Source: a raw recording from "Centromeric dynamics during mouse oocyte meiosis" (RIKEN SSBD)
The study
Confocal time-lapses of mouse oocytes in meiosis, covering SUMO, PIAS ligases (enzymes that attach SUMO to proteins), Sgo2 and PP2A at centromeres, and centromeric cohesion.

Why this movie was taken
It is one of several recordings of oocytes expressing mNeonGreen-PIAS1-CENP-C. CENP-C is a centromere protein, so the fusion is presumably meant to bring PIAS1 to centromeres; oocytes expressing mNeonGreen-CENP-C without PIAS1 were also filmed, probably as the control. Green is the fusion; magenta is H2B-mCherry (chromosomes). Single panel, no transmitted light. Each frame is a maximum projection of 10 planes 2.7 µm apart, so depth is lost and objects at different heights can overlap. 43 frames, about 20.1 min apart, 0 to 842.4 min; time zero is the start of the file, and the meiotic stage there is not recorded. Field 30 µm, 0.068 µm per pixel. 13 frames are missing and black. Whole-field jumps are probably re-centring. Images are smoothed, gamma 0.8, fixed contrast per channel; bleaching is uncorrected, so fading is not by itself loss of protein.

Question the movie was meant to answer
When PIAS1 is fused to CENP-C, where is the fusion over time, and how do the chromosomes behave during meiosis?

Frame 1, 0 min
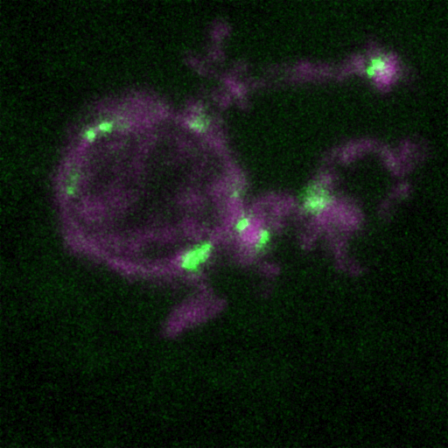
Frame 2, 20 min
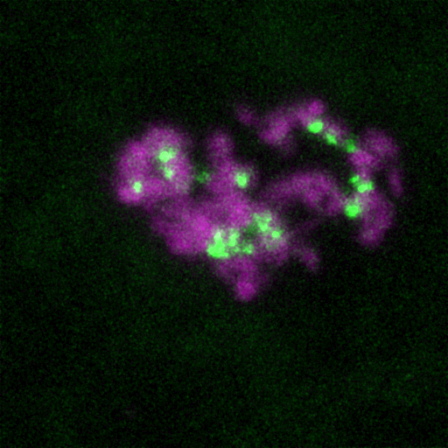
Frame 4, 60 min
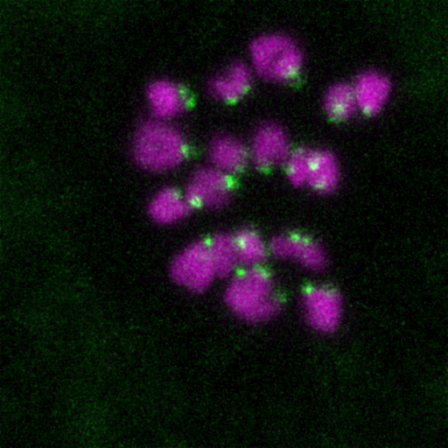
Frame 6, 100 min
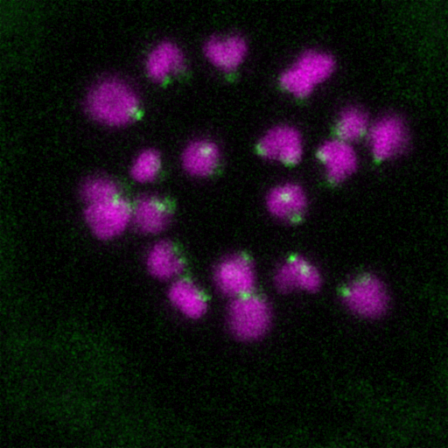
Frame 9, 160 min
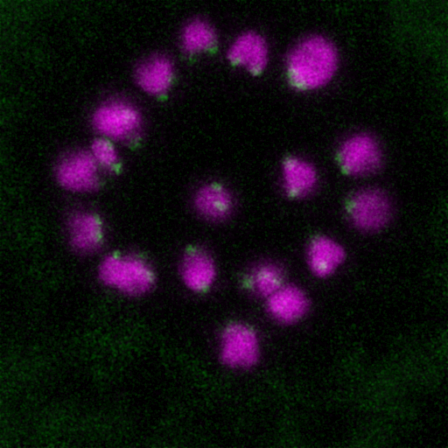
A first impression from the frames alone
PIAS1-CENP-C fades from centromeres through meiosis I while the cytoplasmic haze rises. Frames: foci are saturated at 0-20 min, clear at 60-100 min, weak by 201-401 min and only specks in meiosis II, while the diffuse signal becomes brighter and smoother by 542 min. Simple bleaching should dim both pools, so opposite trends suggest a shift in balance. From the earlier comparison in these notes: two other PIAS1-CENP-C oocytes faded similarly, and CENP-C alone kept more contrast. Inference: the tethered ligase may SUMOylate and evict its own anchor or neighbouring kinetochore proteins. Continued translation of the fusion, or bleaching of a slowly exchanging centromere pool against a replenished cytoplasm, could also explain it.

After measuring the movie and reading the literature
PIAS1-CENP-C fades from centromeres faster than CENP-C alone
In three of three mouse egg cells measured, a centromere protein (CENP-C) fused to a SUMO-attaching enzyme (PIAS1) dimmed at the centromeres over hours, faster than CENP-C alone in the two control cells that could be timed, but why it dims is untested, and the strong rise in green haze was seen in only one cell.

CENP-C normally anchors the kinetochore to centromeric chromatin. Here it is fused to PIAS1, a SUMO ligase. The first reader saw the fusion fade from centromeres as haze rose, and suggested that the ligase evicts its anchor. The tests of that idea (a ligase-dead fusion, matched dose and light, FRAP, SUMO and endogenous CENP-C staining) cannot be run on these movies, so the cause stays untested.

The fading itself is seen in three of three fusion oocytes. From 90 to 360 min after nuclear envelope breakdown the foci fell at 0.37, 0.32 and 0.14 per hour (main, L28, L6), against 0.02 and 0.07 in the two CENP-C oocytes that could be timed (L14, L15). Aligning to breakdown, changing the number of foci, integrating each focus, or dropping the background subtraction kept that order. The third control, L8, was too sparse for a rate, but it passed anaphase and still kept 35% of its early signal late, against 12% or less in every fusion oocyte.

Some measurements pull the other way. L6 is only twice as fast as L15; total focus signal barely separates L6 from L14; one poor L8 frame at 401 min matches L6; and L14 and L15 never reached anaphase. Laser power and mRNA dose are unrecorded. L6, L14 and L15 share a date, interval and frame number, and summed H2B falls no faster in fusion oocytes, but neither fact excludes a light or expression difference.

These are maximum projections, so haze from other depths can cover foci. Laying real late haze over an early frame removed too little to explain the meiosis-I fall. In meiosis II it does hide part of what remains, and the main movie's unsubtracted peak ends at 67% of its early value.

The haze claim fails as a general one. It triples in the main movie, rises slightly in L6 and two controls, and in L28 falls together with the foci. It is first granular and absent from the spindle, then smooth over a small cortical spindle, so projection geometry, autofluorescence or translation could make it. It is not evidence of protein moving out.

I put 65% on a true construct difference in centromere retention and 12% on ligase-driven eviction as a demonstrable new case. The nearest opened paper, PMC6981222, shows hyper-SUMOylation with CENP-C loss after SENP6 removal in human cells; PMC5703878 shows RNF4 acting on SUMOylated PIAS1. What is new is only the description in three oocytes. The likely source, Ding et al. 2018, could not be opened. Practically, in these three oocytes the fusion was not a constant tether into meiosis II.

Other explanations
1. Light dose, expression level or oocyte-to-oocyte variation accounts for the difference (bleaching of a slowly exchanging pool): about 35%. For: no exposure record, small n, wide spread between fusion oocytes. Against: same-day L6 versus L14/L15 with equal frames; summed H2B barely changes in the fusion oocytes (-0.02, +0.03, -0.02 per h) and falls slightly more in controls L14 (-0.06) and L15 (-0.04), whose foci fade less. H2B is a different fluorophore and is replenished, so this is weak.

Within the 65% for a true construct difference: supply limit or weaker binding of a bulky fusion about 30%; degradation of the fusion, for example by auto-SUMOylation and RNF4, about 20%; ligase-driven eviction of its own anchor about 15%. None was tested.

2. Haze masking in the maximum projection: about 3% as the main cause of the meiosis-I fade (overlay test); a real contributor in meiosis II of the main movie.

3. Source of the main-movie haze, judged separately: geometry, depth or autofluorescence about 55%; continued translation about 40%; redistribution from centromeres about 5%. For geometry: granular and spindle-excluded, later smooth over a small cortical spindle; controls L8 and L14 rise a little too; L28 reverses abruptly. Against it: the main rise starts before anaphase and is far larger than elsewhere.

4. Sister separation and the polar body: explains a step at anaphase (L8 drops too), not the earlier fall.

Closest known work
Nearest: PMC6981222 (opened, passages): loss of SENP6 hyper-SUMOylates CENP-C and CENP-I and strips CENP-C and CENP-A from human centromeres without changing total levels. Same: a SUMO enzyme imbalance and less CENP-C at centromeres. Differs: loss of a protease in cultured human cells. What is left as new is only the descriptive point that PIAS1-CENP-C fades in 3 mouse oocytes; SUMO was not measured.
PMC6726658 (opened, passages): SENP6 knockdown depletes CENP-C and other CCAN proteins from chromatin. Same differences.
PMC10172491 (opened, passages): review; poly-SUMO drives centromere-complex turnover, limited SUMO may stabilise it.
PMC5703878 (opened, passages): RNF4 targets SUMOylated PIAS1 for degradation, so the fusion could turn over; human cells, only a small fraction affected.
PMC13679647 (opened, passages): mNeonGreen-CENP-C from injected mRNA at mouse oocyte kinetochores, lower after CENP-A degradation. Same reporter and cell type; no PIAS1.
PMC12436617 (opened, passages): cites Ding et al.; no PIAS1-CENP-C data in the passages read.
PMC6679583 (abstract only): SUMO and protein dynamics in C. elegans oocyte meiosis.

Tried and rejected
Absolute comparison between movies: not used, contrast is set per movie. First frames as baseline: not used (saturation, clustered centromeres). File-clock windows: repeated aligned to nuclear envelope breakdown, same order. Number of foci, disk integration, no noise subtraction, unsubtracted peak: same order of rates. Haze masking as the cause of the meiosis-I fade: tested, rejected. Focus counts: rejected, dominated by noise and arm texture. Chromosome-arm fading as a construct difference: rejected, also in controls (L14 -0.43, L15 -0.15, L6 -0.29 per h). A general haze rise: rejected (L28 falls, L6 small). L8 frame 21 (401 min): compacted chromatin, not a reliable focus value. Meiosis-II rates in main and L28: not used, near noise.

